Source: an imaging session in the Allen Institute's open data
# Inhibitory neurons in visual cortex separate gratings that the mouse need not tell apart

A grating turned through 180° keeps its orientation. At most, its light and dark bars change places. The mouse in this session was rewarded for noticing changes of orientation and never needed to tell such twins apart. Yet four in five of the inhibitory neurons recorded in her primary visual cortex did so. Interneurons near the surface were less active under one grating than under its twin, strikingly for the first ten minutes and modestly thereafter.

Two other events shaped the hour. Halfway through, the mouse stopped working, and her interneurons went on signalling every kind of change as strongly as before. At the end the flashes ceased, and the upper interneurons rose to their highest sustained activity of the session. Their level depended a good deal on which pattern was in view, on running and on the flashes continuing. Their visual responses depended little on whether the mouse acted on what she saw.

## The circuit and the experiment

Cortical inhibition comes from several families of cells. Parvalbumin cells inhibit the bodies of excitatory neurons and somatostatin cells inhibit their dendrites. VIP cells mainly inhibit other interneurons, and they share the upper layers with the interneurons of layer 1. VIP and somatostatin cells suppress each other. Strong gratings favour somatostatin cells and generally suppress VIP cells (Millman et al., 2020, eLife).

Here the calcium indicator jGCaMP8s was targeted to all inhibitory families in one four-month-old female mouse. Nothing in the recording marks a cell's family, so every such assignment below is a guess. A two-photon microscope followed 565 cell bodies in eight planes, 36 to 308 µm deep, about 9.5 times a second. "Upper" means the 295 cells at 36–148 µm, roughly layer 1 and the top of layer 2/3. "Deep" means the 155 cells at 270–308 µm, near the bottom of layer 2/3. Activity is given as percent change in fluorescence (ΔF/F), and differences as percentage points. Light from the surrounding mesh of axons and dendrites, the neuropil, leaks into each cell's signal. "Strict" figures are those left when that light is subtracted in full.

This was an early stage of training, before natural images are introduced. A stationary grating flashed for 250 ms every 750 ms, with grey in between. After a median of 14 flashes it switched to the perpendicular orientation, and a prompt lick earned water. Premature licks postponed the switch. There were 219 such changes, 15 of them with free water, among four gratings rotated to 0°, 90°, 180° and 270°. The twins, 0°/180° and 90°/270°, never followed each other directly. I take them to differ in the position of their bars, although the images were not available to confirm this.

For 32 minutes the mouse worked, catching 71 of the 76 changes that required a lick and also licking at a quarter of the repeats. After six unsettled minutes she effectively quit and caught only 4 of the last 104. She was far from drowsy: her mean running speed rose from 23 to 54 cm/s.

## Upper interneurons run low under one grating

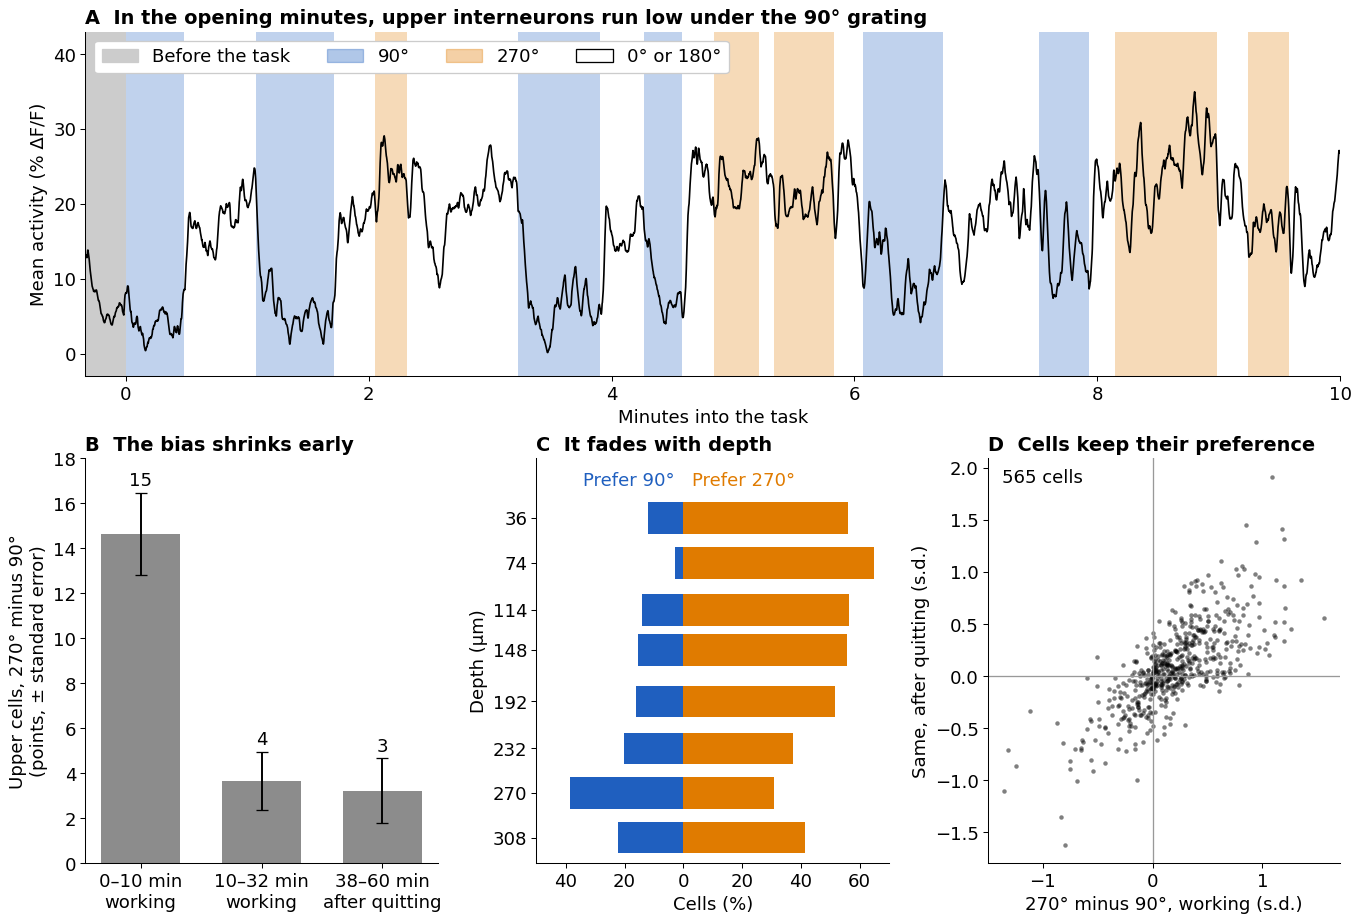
Of the 565 cells, 383 (68%) responded differently to 90° and 270°, and 229 (41%) to 0° and 180°. In all, 81% separated at least one pair of twins, while 70% separated the two orientations. The median cell's difference was 5.5 points between 90° and 270°, 3.0 between 0° and 180°, and 4.1 between orientations. With the labels of the twins shuffled, typically no cell passed the same test.

Near the surface these preferences did not cancel out. Among upper cells, 178 preferred 270° and only 30 preferred 90°. Over the session, the upper population averaged 11.6% during the 90° grating and 16–17% during each of the other three. This bias was 15 points in the first ten minutes (panel A) but only 3–4 afterwards (panel B). Deep cells were nearly as often selective but more evenly divided, 58 to 44 (panel C).

Running and licking do not explain this. While working, the mouse ran at about 24 cm/s under both twins and licked about equally often. Under the strict correction 366 cells still separated them, and the upper bias kept its size. Nor was the selectivity a single population-wide gain, because 365 cells remained selective after allowing for the fluctuation that all cells share.

The likeliest mechanism is an accident of geometry. In the published protocol each bar is about 12° wide (Garrett et al., 2020, eLife), so a small patch of cortex sees only a bar or two. Swapping light for dark changes which excitatory cells respond, and the interneurons inherit the difference. The 90° grating may have recruited cells that inhibit the upper interneurons. It may equally have failed to drive them, since their early level under it, about 6%, matched their level before the task. Two observations sit poorly with the simplest geometric account. The first flash of 90° excited the population as much as the first flash of 270°. Preferences also formed no map across the 400 µm field, and close neighbours were no more alike than distant cells. Pupil size and gaze were not available, and either could contribute.

## Preferences outlast the mouse's interest

Cells kept their preferences when the mouse quit and doubled her speed. Across cells, the preference between 90° and 270° correlated at 0.74 between the two periods (panel D above), and orientation preference at 0.76. Of 326 cells that separated these twins while she worked, 298 leaned the same way afterwards and only two significantly reversed. The population patterns from the working period identified which of the four gratings was showing on 94% of later repeat flashes.

The stability was not perfect. Within a single period, the corresponding correlations were 0.86–0.92. Between periods, the strict correction lowered them to about 0.6. The focus may also have drifted, since upper cells dimmed by 11% over the hour and deep cells brightened by 26%. Quitting left the upper bias about the same, at 3.2 points against 3.7 in the preceding 22 minutes of work. Its large fall had come earlier, as activity under 90° crept up while the mouse was still working steadily. Fixed visual wiring probably sets the sign of each preference, and my guess is that slow habituation wore down the bias.

## Calcium carries the grating through the grey, but this is probably not memory

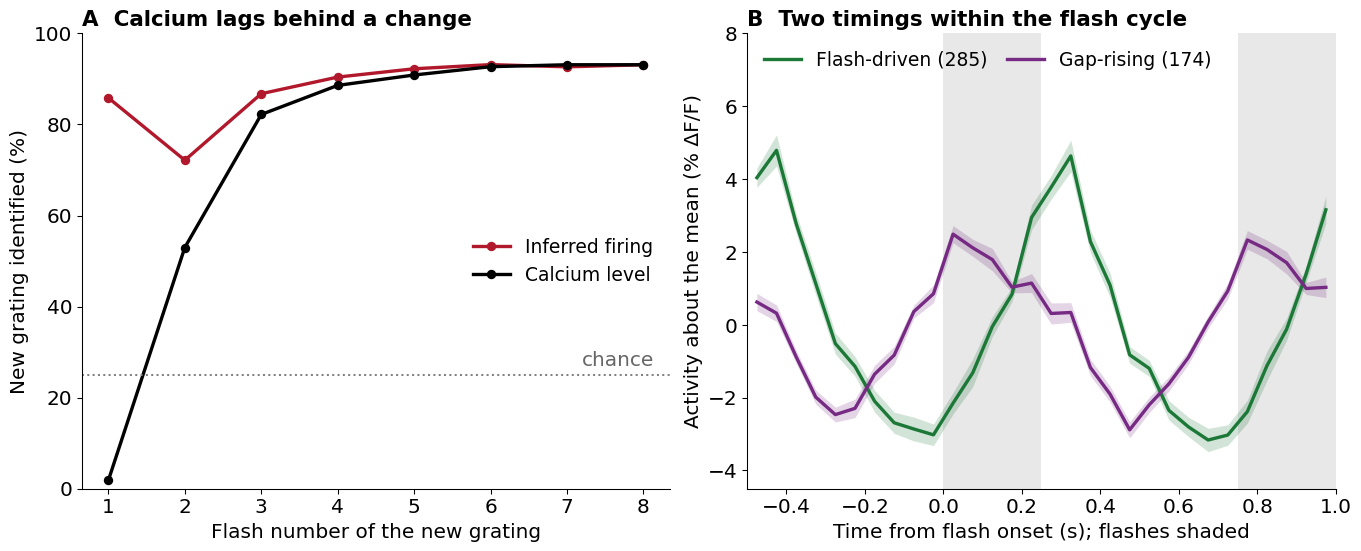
The differences between gratings looked more like steady levels than like pulses. Late in the grey gap, the difference between 90° and 270° was still 97% of its size at the peak of the flash response. Activity in the gap alone identified the grating on 92% of held-out repeat flashes, where chance is 25%.

These levels changed slowly. After a switch, the orientation pattern approached its new value with a time constant of 2.7 s in upper cells (95% interval 2.3–3.3) and 2.0 s in deep cells (1.9–2.2). During the first flash of a new grating and the gap after it, the calcium levels still pointed to the old grating 82% of the time. They pointed to the new one only 2% of the time (panel A).

It is tempting to read this as the memory that the task requires, but the evidence argues against it. Firing inferred from the rises in calcium identified the new grating on 86% of first flashes, and the old one on just 2%. Fluorescence was also slow to fall when the mouse came to a long halt, with a time constant near 1.4 s. The cells' drive therefore seems to switch at once, while their calcium sums over the last three or four flashes. Inferred firing treats slow decay as calcium by design, however, so some lasting firing could be missed.

## A third of the cells climb before the flash

On top of these levels ran two rhythms (panel B above, strict correction). Half the cells, 285, were flash-driven: they were lowest just before a flash and peaked about 0.3 s after its onset. Another 174 (31%) were gap-rising. They began to climb about a quarter of a second before the flash, peaked near its onset and then declined. Of the gap-rising cells identified with one orientation, 94% also climbed with the other. The climb persisted after the mouse quit, when her speed hardly varied with the flashes, so it does not reflect preparation to lick.

Flash responses grew with depth, from a median of 1.9 points in upper cells to 5.2 in deep cells. Neuropil matters for these counts. With the ordinary correction 90% of all cells seemed to rise with the flash, against 61% with the strict one.

The upper gap-rising cells were the most lopsided group: 64 preferred 270° and only 4 preferred 90°. Upper flash-driven cells leaned the same way less strongly, 73 to 25. Deep gap-rising cells had no bias, 15 to 16, so timing alone does not define a cell type.

VIP cells are known to ramp up between familiar natural images in well-trained mice and to be suppressed at image onset (Garrett et al., 2020). This session shows similar ramps already at the grating stage. They need not be predictions. A cell that is inhibited by each flash and then recovers would trace the same curve, and electrical recordings in this task show ramps that continue straight through an omitted image (Nitzan and Buzsáki, 2025, Science Advances).

## When the flashes end, the upper layers surge

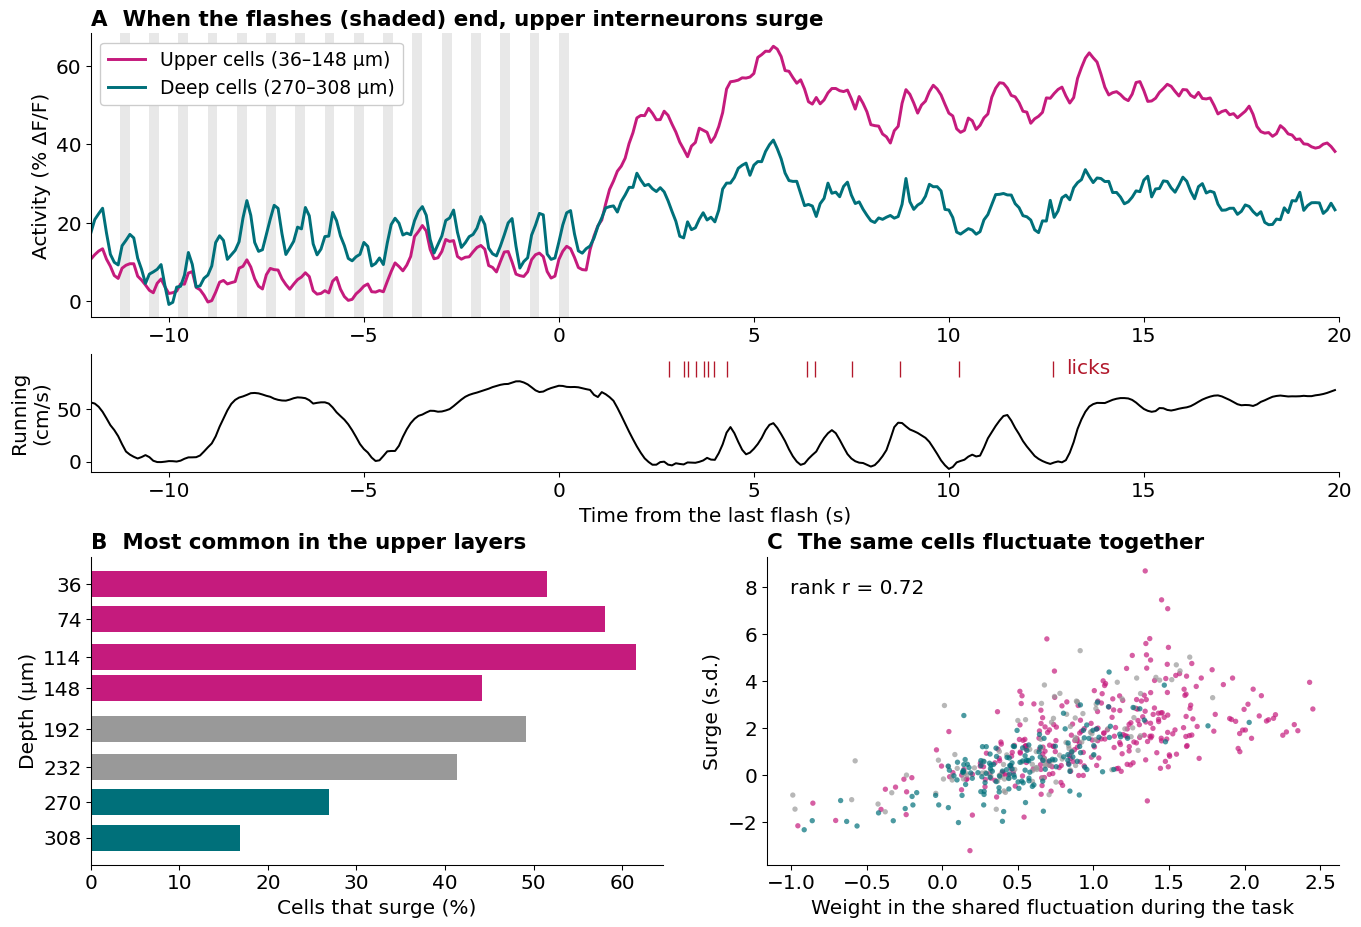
No flash was ever omitted in this session, so the end of the task was the first break in an hour of rhythm. About 0.8 s after the last flash began, when the next was due, the upper cells started to climb and kept going. Their mean activity rose from 10% to 50% and stayed high for the remaining 20 s of recording. No equally long stretch of the task had averaged more than 29%. Deep cells rose only from 15% to 26%.

In all, 245 cells (43%; 199 under the strict correction) rose beyond their usual range of fluctuation, and 21 fell. The surge involved 54% of upper cells and 22% of deep ones. Among upper cells, the gap-rising ones gained a median of 40 points and the flash-driven ones 27.

Running cannot account for it. The surge grew while the mouse was braking, which normally lowered activity, and it persisted when she ran again. It began two seconds before her first lick. The mere absence of gratings seems not to be enough either. In the 20 stimulus-free seconds before the task, with the mouse running at 42 cm/s, upper cells averaged only 6%.

The surge used a pattern that was already present during the task. Beyond the effects of gratings, running and reward, the cells shared one dominant fluctuation, which carried 22% of their remaining variance. The cells most involved in it surged most (rank correlation 0.72, panel C). The link held at 0.62 after allowing for depth, brightness, signal quality and sensitivity to running. Cells that were lower under 90° than 270° also tended to surge more, though this relation was weaker (0.34).

My guess is that an upper ensemble, rich in VIP and layer 1 cells, receives a strong arousal-related drive that each flash holds in check. Removing the flashes would release it, and the surprise would add to the drive. The mouse seems to have noticed, since she stopped and licked. This happened only once, however, and I cannot exclude a change in screen brightness as the task closed.

## The change response survives quitting

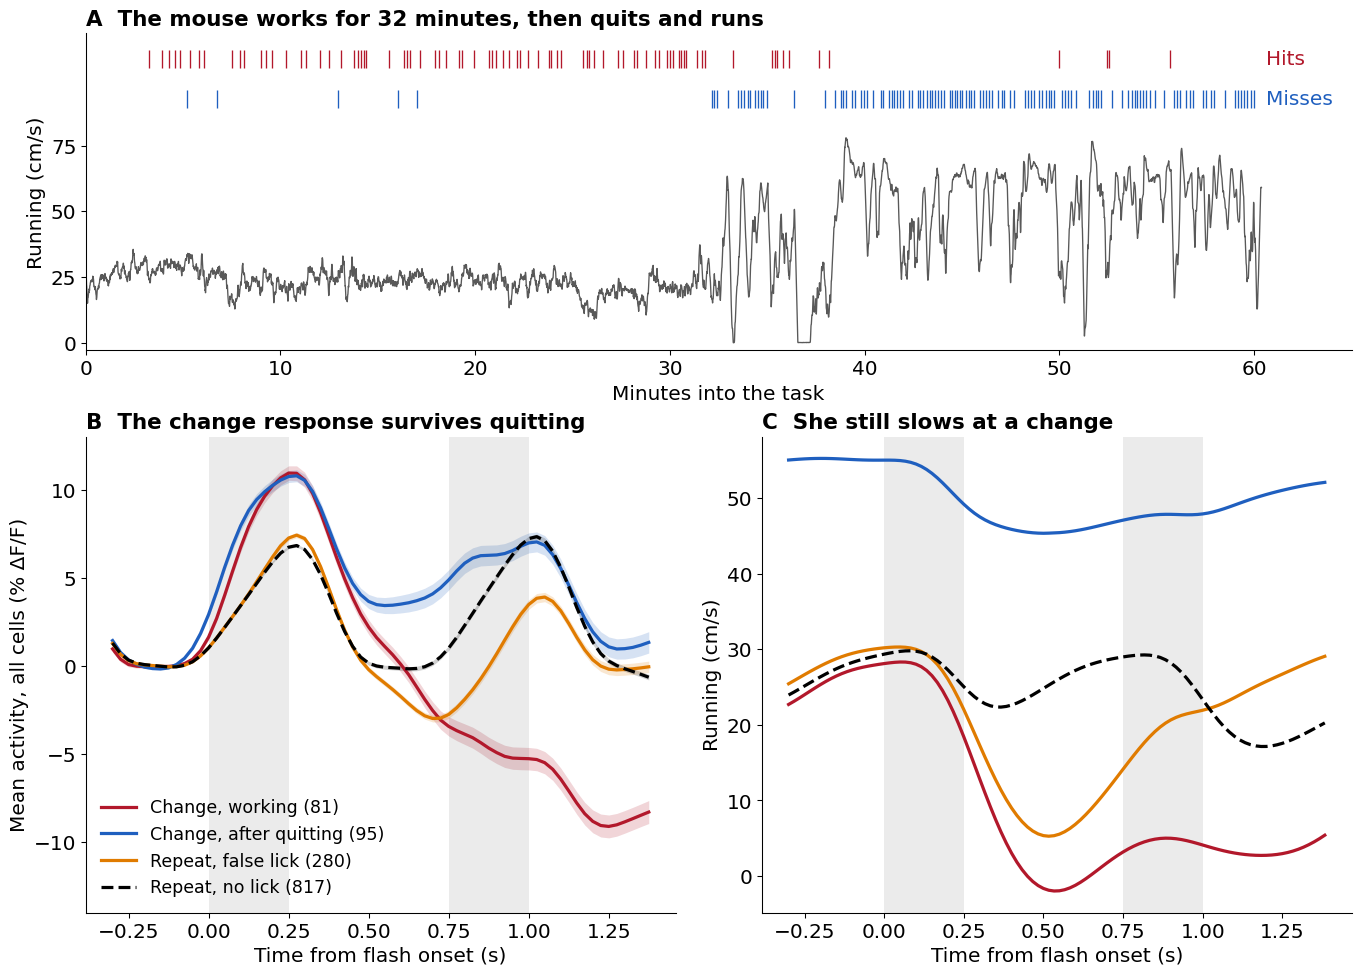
A changed grating evoked nearly twice the response of the repeat before it. In the first quarter second, the average cell rose by 8.3 points against 4.6 while the mouse worked. For changes that she later let pass without a lick, the figures were 8.9 against 4.8. The extra response did not differ between the periods (3.7 ± 0.4 and 4.1 ± 0.3 points, with standard errors), and under the strict correction it was 2.4 in both. The population pattern for ignored changes also picked out changes during the working period. It scored 0.96 on a scale where 0.5 is chance and 1 is perfect.

Overall, 55% of cells responded significantly more to changes, or 28% under the strict correction. These were mostly flash-driven cells. By the strict measure 47% of that group were enhanced, against 11% of gap-rising cells. The probable cause is adaptation: repeats weaken the excitatory inputs tuned to one orientation, and a change recruits rested ones.

The mouse's legs show that changes still reached behaviour. On 95 late changes with no lick or reward nearby, she slowed by 9 cm/s on average (panel C), whereas repeats left her speed unchanged. Her misses therefore look like a loss of motivation, with detection at least partly intact. Larger neural responses went with harder braking (rank correlation 0.4), though these cells need not be its cause.

## False licks have no detectable precursor

If the mouse licked at repeats because her visual cortex mistook them for changes, those flashes should have evoked change-like responses. They did not. The early response was 4.7 points on 280 repeats that drew a lick and 4.5 on 817 that did not (panel B above). The pattern across cells was, if anything, slightly less change-like before a false lick. Activity in the preceding grey gap predicted nothing, scoring 0.51 where shuffled trials gave 0.46–0.55.

The cells did come to predict the lick about 0.2 s after flash onset, with a score of 0.70. By then the mouse was already braking, and her running alone scored 0.78. False licks and correct licks had the same median delay, 0.40 s. She also slowed briefly at flashes that drew no lick, as if getting ready each time. The false licks were probably guesses timed by the flash and decided outside this inhibitory population.

## Stopping to drink lowers nearly all the interneurons

About a second after a reward, 515 cells (91%) were less active than before the change, and the population had dropped by 10 points. Only 15 cells rose. Under the strict correction, 420 fell and 34 rose. Even among the gap-rising cells, the best candidates for VIP cells, 97% fell. This contrasts with the report that reward activates most VIP cells across the cortex during early learning of an auditory task (Szadai et al., 2022, eLife).

Much of the reason is probably that this mouse ran almost 90% of the time and stopped to drink. Running raises the activity of VIP, somatostatin and parvalbumin cells during visual stimulation (Pakan et al., 2016, eLife). During her longest halt, over 40 s of licking without reward, 94% of cells were below their running level. But stopping explains only about 60% of the dip. Among stops lasting about a second, 32 unrewarded ones lowered activity by 6.5 points, with or without licking, whereas 59 rewarded ones lowered it by 11. The remainder could come from drinking itself or from a brief fall in arousal. A small excitation by reward could be hidden beneath the dip.

## What the session suggests

In this one mouse, the interneurons behaved as a sensory and state-driven population with little sign of the decision to lick. Depth mattered: deep cells followed each flash more strongly and divided their preferences fairly evenly, while upper cells moved together, ran lower under one grating and surged when the flashes ended. Which grating left them low is probably a property of this patch of cortex. The broader lesson is that two stimuli of the same orientation, equivalent for the task, can keep the upper inhibitory network at different levels for tens of seconds at a time, as they did most strongly in the opening minutes here.

